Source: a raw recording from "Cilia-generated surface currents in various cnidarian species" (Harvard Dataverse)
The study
The authors filmed live cnidarians of many groups (corals, anemones, octocorals, hydrozoans, jellyfish and others) after applying a concentrated suspension of fluorescent beads, to trace any water movement along the body surface. There are usually three specimens or colonies per species, with no recorded treatments or controls.

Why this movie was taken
It is one recording of that survey, showing specimen #2 of three Craterolophus convolvulus, a stalked jellyfish (staurozoan) with clusters of knobbed tentacles. It is a single view, magnified colour-camera video under red fluorescence lighting. Beads (63-75 µm) are the bright dots, clumps or clouds, and discs when out of focus; glow enlarges them. Cilia are not labelled and no tissue stain is recorded. Bead application time, animal orientation and µm/pixel are unknown. Excerpt from 16.0 to 45.9 s of a 95 s video, chosen for a steady view: 300 frames, 0.1001 s apart (one in 3 kept), shrunk 4.50x, gamma 0.7. Beads can also move through sinking, leftover flow or the animal's own movements, and can stick in mucus; whole-view shifts and focus or brightness changes can come from the camera or operator.

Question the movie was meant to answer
Do beads on or near the animal's surface move, and if so where, in which direction, and together with the body or independently of it?

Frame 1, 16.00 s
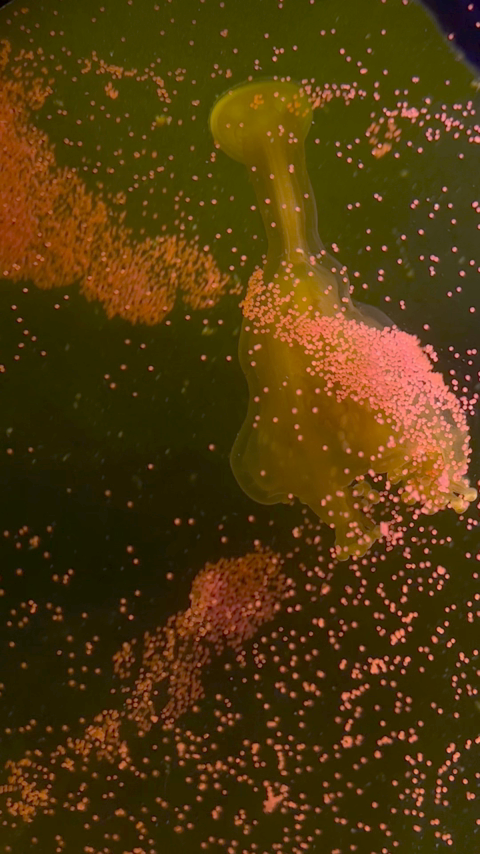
The animal is a stalked jellyfish, a polyp-shaped medusozoan that normally lives attached rather than swimming. Its flared pedal disc, which in life grips the substrate with adhesive secretions, leads through a narrow stalk to the broad calyx. At the calyx margin, short arms carry clusters of knobbed tentacles. In staurozoans generally, these knobs are packed with stinging cells, and muscles in the calyx and arms bend captured prey toward the mouth. The clear rim around the denser interior is probably mesoglea, the elastic gel between epidermis and gastrodermis that muscle contraction works against.

The experiment asks whether the outer epithelium also moves water. Beating surface cilia could carry beads steadily along a stationary body wall, whereas muscle would move beads and tissue together; mucus could simply hold them.

At this moment the calyx looks partly closed: it bulges below the stalk, one arm protrudes with crowded knobs, others huddle at the far margin, and the rounded bare-flank corner shows no tentacles. A dense bead sheet lies over one flank from the stalk junction toward the tentacles, while the opposite flank is nearly bare. That asymmetry could reflect where beads were dropped and settled, or mucus capture, as easily as transport; a single frame cannot show flow or confirm that the disc is attached.

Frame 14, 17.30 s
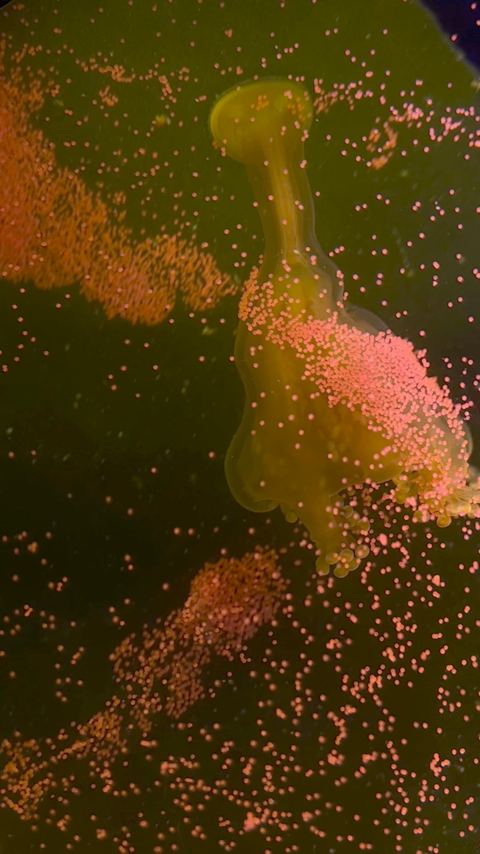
The jellyfish is swinging its calyx toward the bare flank while its pedal disc stays still. Over 1.3 s the covered flank draws in by two to three bead widths as the bare flank moves out by up to two, so both walls travel the same way and the upper stalk follows slightly. One arm swings with the calyx and reaches farther out; its crowded knobs separate into a distinct cluster, and more knobs show along the margin. Craterolophus has longitudinal muscle in its calyx but no such bands in its stalk (PMC5088631), so relaxing calyx and arm muscles with mesogleal recoil are a likely cause, though one-sided contraction could look similar.

Moving water may also push the calyx. Free beads beyond the tentacles sweep away from the base and toward the bare side at about three bead widths per second, even far from the arm, and are slowing, while those over the disc move toward the covered side. Such widespread motion is probably left over from handling rather than made by the arm. The bead sheet travels more slowly, with the calyx wall, and keeps its shape, as expected if beads rest on or stick to the epidermis; no separate stream along it is evident.

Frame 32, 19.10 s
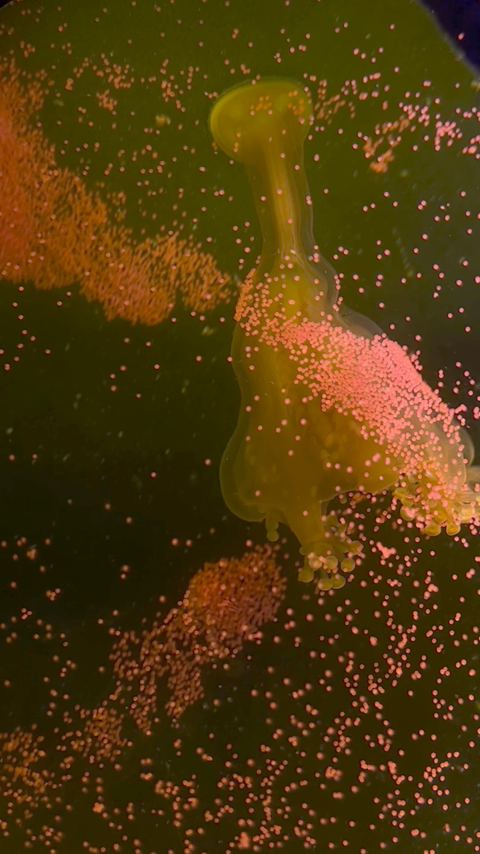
The jellyfish keeps unfolding its margin while its calyx continues to swing toward the bare flank. Over 1.8 s the covered flank draws in another two to three bead widths and the bare-flank margin bulges outward and downward; the pedal disc stays in place. The arm swings the same way and reaches slightly farther. Its tentacles spread, so separate knobs and some of their stems show, while another knobbed tentacle emerges beside it, probably from a neighbouring cluster. This continuous, pulse-free motion fits slow relaxation of calyx and arm muscles with mesogleal recoil, although gradual one-sided contraction, or drag from the moving water, could also turn the calyx. Spread tentacles would expose more stinging-cell-bearing surface, but no capture is visible.

The bead sheet moves with the calyx wall and stays coherent, again behaving like a passive load. The dense bead patch near the arm tip hardly moves, so the arm is not visibly drawing it in. Free beads beyond the tentacles still sweep away from the base at over one bead width per second, about half their earlier speed, and those over the disc still move toward the covered side. A fading flow that also runs far from the animal is probably leftover. No distinct surface stream appears.

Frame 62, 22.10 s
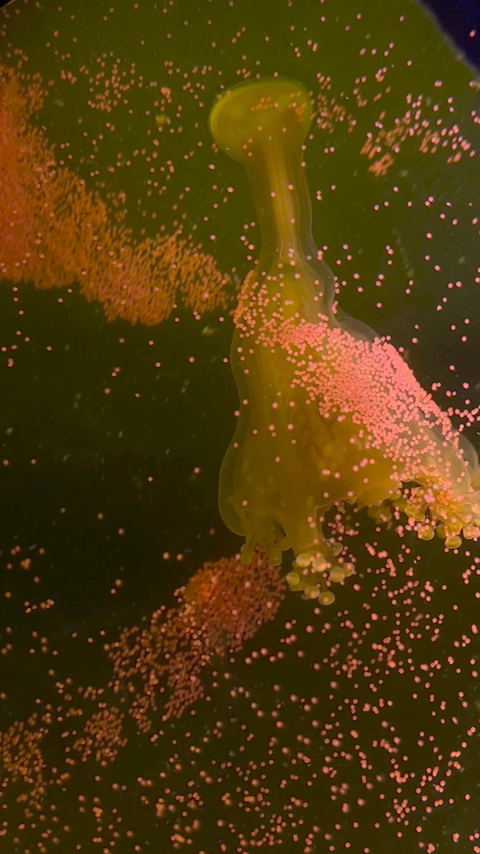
The jellyfish keeps unfolding its calyx margin, now on both sides of the leading arm. Gradually over 3 s, that arm extends a little farther, two knobbed tentacles emerge and lengthen at the bare-flank margin, and the cluster at the far margin opens and moves away from the base. The bare flank lengthens toward its tip, while the pedal disc and stalk hold still. This broader, pulse-free extension fits slow muscle relaxation and mesogleal recoil better than a turn of one arm, though local contraction could still contribute.

The water moves in several directions at once. Beyond the tentacles, some free beads still head away from the base while others among them return toward it and the bare side; beads over the calyx cross toward the bare side faster than the tissue beneath, and those over the disc go toward the covered side. Opposing streams that extend well away from the animal point to a leftover circulation, probably layered by depth, rather than a current made by the epidermis. Dense patches barely move and are probably settled on the dish. The tentacles reach the edge of one patch without disturbing it, so they may lie above it. The flank's bead sheet stays coherent, with no clear ciliary transport.

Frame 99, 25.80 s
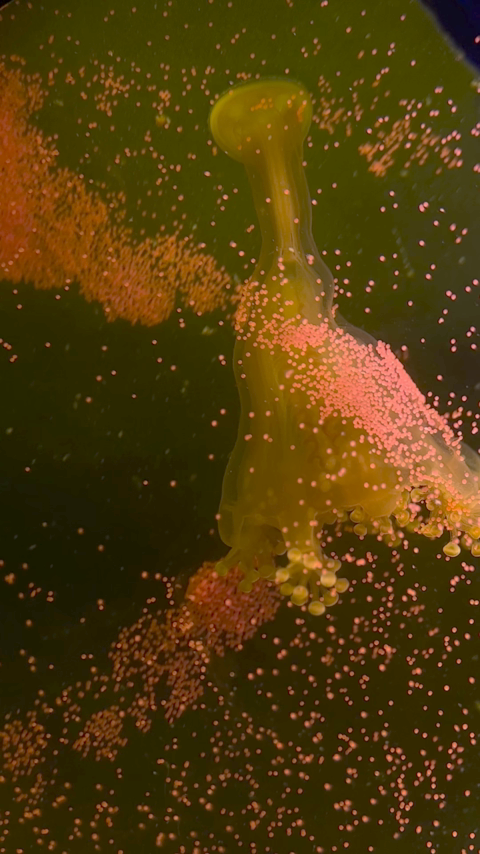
The jellyfish is mostly opening its tentacle clusters now, while the arms beneath them lengthen only slightly. Over 3.7 s, knobs on the leading arm fan out evenly on visible stems, and the bare-flank tentacles reach farther. More separate knobs also show between the leading arm and the far cluster. The middle of the bare flank meanwhile draws in by about one bead width, back toward the covered side, so the calyx does not simply widen; some local contraction or sway may accompany the relaxation and mesogleal recoil that the slow spreading suggests. Each tentacle probably also extends by its own muscles. Spreading the knobs, where staurozoans concentrate stinging cells, would increase the chance of touching prey; no capture is visible.

The bare-flank tentacles now lie over the dense bead patch and remain visible there, supporting the idea that they pass above it. Its main body stays put, so the tentacles neither sweep it up nor drive an obvious current. Sparse beads over the calyx cross toward the bare side at about one bead width per second while the tissue beneath shifts slightly the other way, so they are probably suspended above it. Beads on that side beyond the animal move similarly. The flank's bead sheet stays coherent, with no distinct ciliary stream evident.

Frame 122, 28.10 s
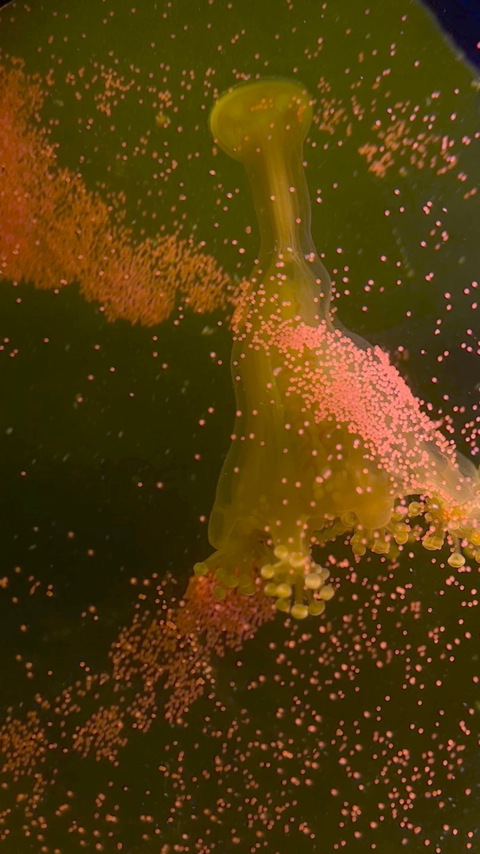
The jellyfish is now widening its calyx margin, and a middle arm begins to push out between the leading arm and the far cluster. Over 2.3 s the lower bare flank swings outward by about one bead width and the leading arm travels farther the same way, its already spread knobs keeping much the same arrangement. The rounded middle lobe extends away from the base, carrying knobs on short stems, while a few knobs at the far margin move slightly outward and away from the base. Higher up, the covered flank draws inward below the stalk, so the calyx narrows there as its margin spreads. The diverging margins look like opening by relaxation and mesogleal recoil, but the inward-moving shoulder means bending of the calyx probably adds to it.

Sparse beads over the calyx move toward the bare side about three times faster than the bare flank does, and beads in the water beyond that flank move the same way, so most probably float above the epidermis rather than ride on it. Streams beyond the tentacles still run in opposing directions, favouring leftover flow. The dense sheet moves with the covered wall and stays coherent, without a separate stream suggesting ciliary transport.

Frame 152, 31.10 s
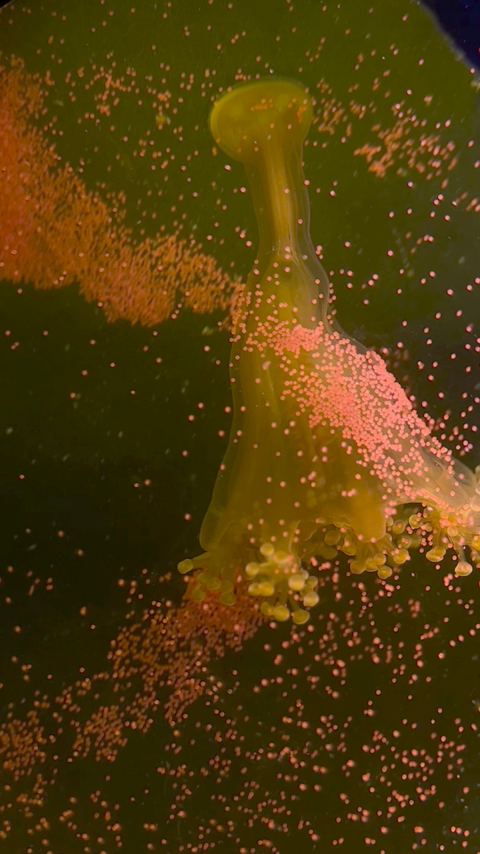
The jellyfish keeps widening its calyx margin while its middle arm pushes steadily out. Over 3 s the lobe between the leading arm and the far cluster lengthens away from the base into a distinct arm, and its tentacles hang farther out on visible stems. The bare flank and leading arm swing outward, and a corner tentacle extends so that its knob stands clear of the wall. The far-margin knobs move slightly the opposite way and away from the base. This divergence around a still pedal disc favours opening over a whole-body tilt, although the covered flank still draws in by one to two bead widths, so some bending continues. The smooth, pulse-free course fits muscle relaxation with mesogleal recoil, probably joined by extension of individual tentacles, although muscle activity cannot be seen directly.

The dense bead sheet shifts with the wall and stays coherent, so the beads still look like a passive load on epidermis or mucus. Sparse beads over the lower calyx move toward the bare side about twice as fast as the tissue, like free beads beyond that flank, so water drifting over the animal explains them better than carriage by it. No organised stream runs along the body surface, so ciliary transport remains undemonstrated, not excluded.

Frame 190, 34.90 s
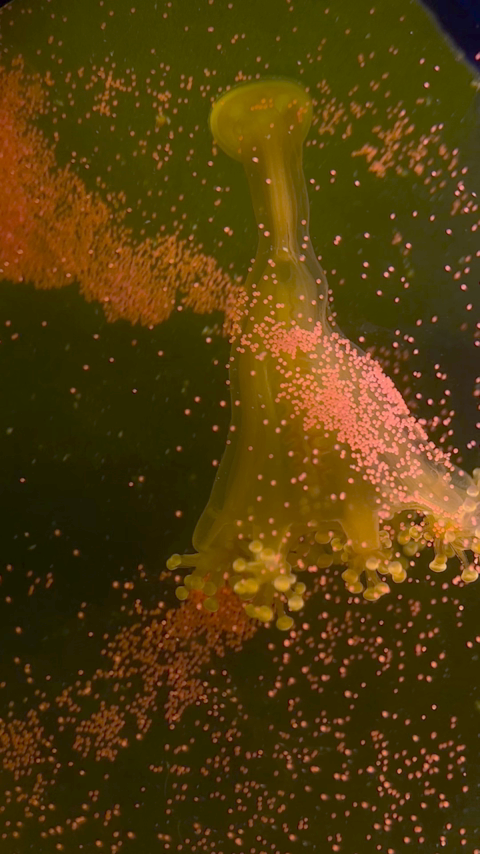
The jellyfish keeps flaring its calyx, and the arm between the leading cluster and the far margin goes on unfolding, a little more slowly. Over 3.8 s this middle arm stands out more clearly from the margin and its tentacles lengthen away from the base, turning a crowded row of knobs into a hanging, separated cluster. The bare flank and leading arm swing farther outward, a second corner knob clears the wall, and the far-margin tentacles hang lower. The motion remains gradual, and arms differ in timing, so each probably has some local control of its own muscles, with mesogleal recoil assisting; in Craterolophus the marginal coronal muscle is itself split into eight sections between the arms (PMC5088631).

The bead-covered flank bows slightly inward below the stalk while its margin stays splayed, so some bending toward the bare side probably accompanies the opening. The bead sheet follows that wall with little rearrangement, still favouring passive carriage. Free beads no longer share one direction: near the tentacles they drift gently toward the bare side, but farther beyond many head toward the covered side, and about a third there now lie still, probably settled on the dish. That fits a dying leftover circulation; no independent surface stream is evident.

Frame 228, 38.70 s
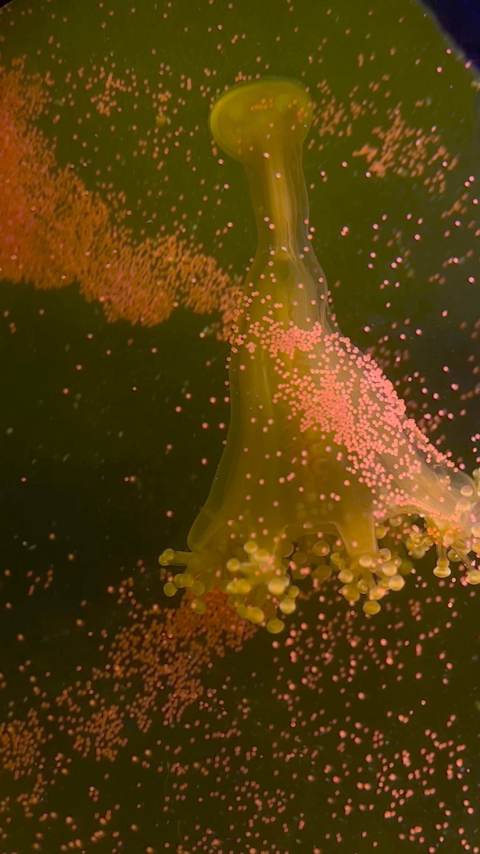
The jellyfish is now mainly opening its middle arm, while the rest of the calyx margin flares more slightly. Over 3.8 s the tip of this arm pushes steadily away from the base, and its hanging bunch of tentacles spreads into a rosette of separate knobs, as the leading cluster's did earlier. This supports arms opening on their own schedules, each probably lengthening as its local muscles relax and individual tentacles extend. The leading arm and corner tentacles keep swinging toward the bare side with little rearrangement, while the far cluster edges the opposite way. With the pedal disc and stalk still fixed, that divergence keeps margin widening the best reading.

The bead sheet holds its outline on the flank and hardly moves, behaving as a passive load. Free beads beside the bare flank drift gently outward, whereas most of those still moving well beyond the tentacles travel the opposite way, toward the covered side and away from the base, at about one bead width per second. The arms cannot be driving that stream, so leftover circulation is likelier. About half the beads beyond the tentacles now lie still, probably settled. The dense patch beneath the leading arm stays put, and no surface stream suggesting ciliary transport is evident.

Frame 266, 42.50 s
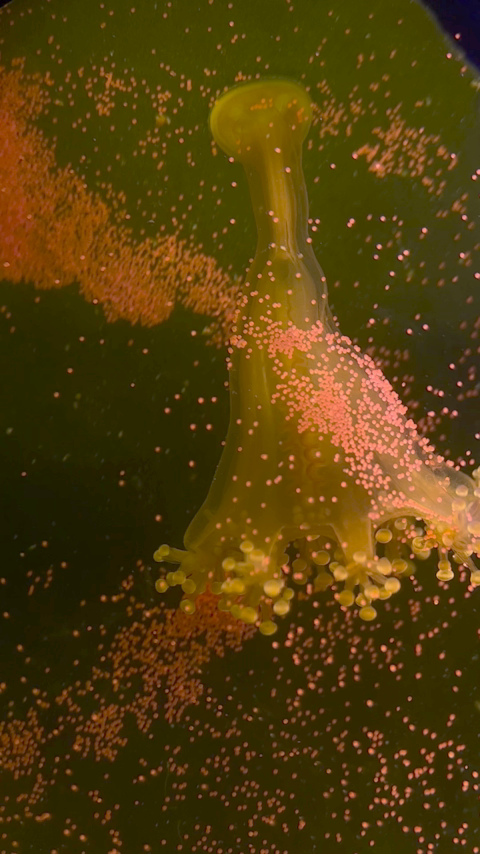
The jellyfish is still spreading its tentacle clusters, most clearly on the middle arm, where the tentacles lengthen and fan until stems and gaps show between the knobs. The leading cluster passed through this stage earlier and now changes little internally as its arm carries it toward the bare flank. Over 3.8 s that leading arm moves mostly sideways, the middle arm less sideways and more away from the base, and the far tentacles mainly away from the base with a slight move to the opposite side. This graded fan around a fixed pedal disc fits a margin opening as muscles relax and mesoglea recoils, with tentacle extension added, better than bending alone. Spaced knobs would cover more water for prey contact.

The bead sheet keeps its pattern on the flank and is nearly still, at about a tenth of a bead width per second. Free beads beside and over the lower bare flank drift gently toward the bare side, but most of those still moving farther beyond the tentacles head away from the base, many toward the covered side. These differing directions favour leftover circulation. No bead stream along the epidermis appears, so cilia-driven transport remains unsupported.

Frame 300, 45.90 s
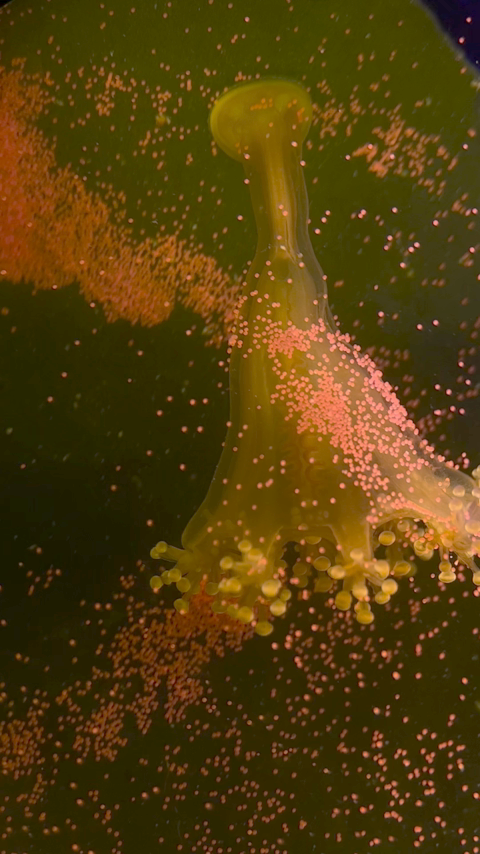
The jellyfish is still opening its calyx margin, but only slightly, as an already largely spread animal would. The bare-flank corner and leading arm edge farther outward, the middle arm's tentacles lengthen a little away from the base and gaps between their knobs widen, while the far tentacles shift slightly the opposite way. With the pedal disc fixed, this still fits muscle relaxation and mesogleal recoil, now probably nearing the end of their range.

The water still circulates in layers. Free beads beside and over the lower bare flank drift toward the bare side, while most still moving well beyond the tentacles head away from the base and toward the covered side. Beside the stalk on the covered side, two groups pass each other: one moves obliquely toward the base and away from the stalk, the other toward the stalk. About two thirds of the beads beyond the tentacles now lie still, probably settled on the dish. Such opposing layers suggest leftover circulation, although a current made by the animal is possible. With the wall almost at rest, the dense sheet barely moves, at under a tenth of a bead width per second against roughly half to one for the free beads, so nothing shows surface cilia carrying beads along the epidermis.

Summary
The stalked jellyfish opened its calyx while its pedal disc stayed almost still. At 16.0 s the arms and tentacles were gathered at the margin. By 19.1 s the calyx had swung toward the bare flank and the leading arm had extended; by 22.1 s tentacles showed at the bare-flank corner. Knobs on the leading arm had fanned out by 25.8 s. The middle arm began to emerge between 25.8 and 28.1 s, became a distinct arm by 31.1 s and spread its cluster until about 42.5 s. The upper covered flank drew inward, mostly before 35 s, as the margin widened. Opening had slowed by 45.9 s.

The smooth, pulse-free course fits muscles relaxing while elastic mesoglea recoils, with tentacles extending too; neither muscle activity nor recoil was measured, and the early swing may have been helped by moving water. In staurozoans, spread tentacles place stinging cells where prey may touch them, but no capture occurred.

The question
The movie answers this largely. The flank's bead sheet moved with the calyx wall, fastest at 16.0 to 19.1 s. Once the wall was almost at rest (42.5 to 45.9 s) the sheet moved less than a tenth of a bead width per second, while free beads still moved at roughly half to one. The same contrast appears in the other two specimens, where beads on the body lie nearly still as nearby free beads drift.

Free beads moved independently of the body. They started at about three bead widths per second beyond the tentacles, mostly away from the base, and slowed within seconds. Opposing streams then ran beyond the tentacles, over the calyx and beside the stalk, and still beads rose from almost none to about two thirds beyond the tentacles, probably by settling. Sparse beads over the lower calyx crossed toward the bare side faster than the tissue, like those in the water beside it. This fits a fading leftover circulation. No distinct ciliary stream appears along the epidermis, but very slow transport, or a weak animal-made current hidden in the circulation, cannot be excluded.

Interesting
First, the arms opened in sequence: leading arm from 16.0 s, middle arm mainly 25.8 to 38.7 s. This could mean each arm's muscles are controlled partly locally; Craterolophus has eight separate coronal muscle sections between its arms (PMC5088631). I am confident of the timing, less of the cause, since viewing angle affects when knobs appear. Multi-angle filming with touch to single arms, with and without a muscle relaxant, would test it.

Second, the bead sheet thinned by spreading. Neighbouring beads moved apart by a few per cent in each quarter of the excerpt, more around the calyx than along the flank, and the number detected did not fall. Wall stretch as the calyx widened is the likeliest explanation, but sliding on mucus could contribute; my confidence is moderate. Tracking beads against tissue-fixed marks, in motile and ciliary-arrested animals, would separate these.

Third, most opened knobs looked largely free of beads although the flank was loaded (38.7 to 45.9 s), while a small bead clump stayed lodged among the far tentacles. The knobs may hold inert particles poorly, or simply have met few while folded. My confidence is low. Equal bead doses on already opened animals, compared with prey-extract-coated beads, would test retention.

